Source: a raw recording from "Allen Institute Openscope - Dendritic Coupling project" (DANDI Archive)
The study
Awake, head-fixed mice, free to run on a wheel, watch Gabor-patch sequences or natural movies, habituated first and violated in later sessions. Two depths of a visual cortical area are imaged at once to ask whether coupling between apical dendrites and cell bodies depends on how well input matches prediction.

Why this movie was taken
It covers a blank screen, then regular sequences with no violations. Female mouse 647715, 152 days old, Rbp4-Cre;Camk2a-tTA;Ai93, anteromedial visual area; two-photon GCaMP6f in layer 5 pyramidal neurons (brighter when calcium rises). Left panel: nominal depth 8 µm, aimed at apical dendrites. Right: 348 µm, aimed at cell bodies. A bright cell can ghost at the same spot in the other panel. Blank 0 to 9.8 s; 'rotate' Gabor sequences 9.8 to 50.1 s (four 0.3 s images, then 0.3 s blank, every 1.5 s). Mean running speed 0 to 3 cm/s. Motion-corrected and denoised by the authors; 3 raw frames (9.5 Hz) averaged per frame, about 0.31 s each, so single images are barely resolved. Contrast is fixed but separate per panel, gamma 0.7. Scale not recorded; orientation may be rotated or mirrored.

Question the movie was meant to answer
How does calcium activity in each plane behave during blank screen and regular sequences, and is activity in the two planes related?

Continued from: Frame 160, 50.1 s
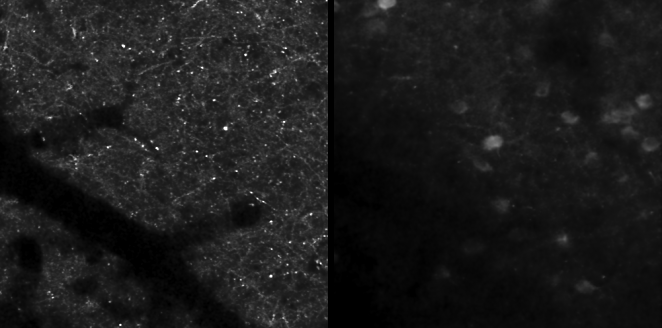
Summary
Layer 5 pyramidal neurons integrate input at deep cell bodies and in superficial apical tufts. Spikes can invade the tuft, and dendritic calcium spikes can promote somatic bursts; GCaMP6f reports the resulting calcium. Throughout this movie, activity was sparse and passed between individual cells and branches while most somata stayed near rest.

Under the blank screen, a central soma and a winding tuft dendrite rose together at 0.9 s, an edge soma fired at 3.8 s, a soma cluster and several tuft dendrites peaked together at 5.0 s, and tuft branches filled without a clear somatic partner at 2.5 and 8.8 s. Sequence onset at 9.8 s brought a faint diffuse brightening but did not recruit most cells. A neuron beside the cluster then burst about seven times between 12.3 and 34.0 s and again at 47.0 s, usually with one short tuft segment. The edge neuron refilled repeatedly from 18.0 to 41.3 s without a consistent tuft branch. A large tuft event at 41.9 s had no somatic match. At 48.2 to 48.5 s the central soma and winding dendrite filled together again. Thin branches usually emptied within a few hundred milliseconds, whereas somata took a second or more.

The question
The movie answers this partly. Both planes show sparse, brief, shifting activity under the blank screen and the sequences, and tuft activity is similar in the two periods. A diffuse rise of a few percent after 9.8 s, also seen in two other recordings, may be weak shared neuropil input, stray light or drift. The planes are sometimes related: the central soma and winding dendrite were clearly active only together, at 0.6 to 0.9 and 48.2 to 48.5 s, and a short tuft segment lit with most bursts of the neuron beside the cluster and not otherwise. Other coincidences did not repeat: tuft sets that lit with a corner soma at 7.6 s and with the cluster at 5.0 s returned, the second only partly, at 37.2 and 37.8 s without them. Many tuft events lack a partner, as at 8.8, 41.9 and 46.3 s. This does not prove independence. In primary visual cortex almost all layer 5 tuft events accompanied somatic ones, while about 40% of somatic events faded before the tuft (PMC6974354), so unseen somata are the likelier source. Averages of 0.3 s cannot show which compartment led. Without violations, dependence on prediction is untested.

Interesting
First, the short oblique tuft segment brightened with the neuron beside the cluster at 13.6, 22.7, 29.0, 30.3 and 34.0 s, faintly at 47.0 s, and not at 12.3 s. It may be a branch that weaker bursts fail to invade. Confidence is moderate; trace it through a stack. The bursts themselves began at scattered times within sequences, so a late-image response is not supported.

Second, a fork, a long branch and a bent lower-edge segment filled, wholly or in part, at 8.8, 11.0, 25.2, 30.3 and 36.6 s. They are probably one neuron's tuft. The edge soma rose with them at 11.0, 25.2 and 36.6 s but not at 8.8 or 30.3 s, so it is probably not the source, though shared input is possible. That they form one unit is likely; finding their soma needs neighbouring depths.

Third, a deep branched process did not fill in the blank, then filled at least nine times, including 10.4, 14.2, 17.0, 20.8, 33.4, 35.9 and 44.8 s, at no fixed time within sequences. It may be a branch point of an unseen neuron that became active by state or by stimulus. The filling is clear, but one 9.8 s blank cannot decide; alternate blank and sequence periods.

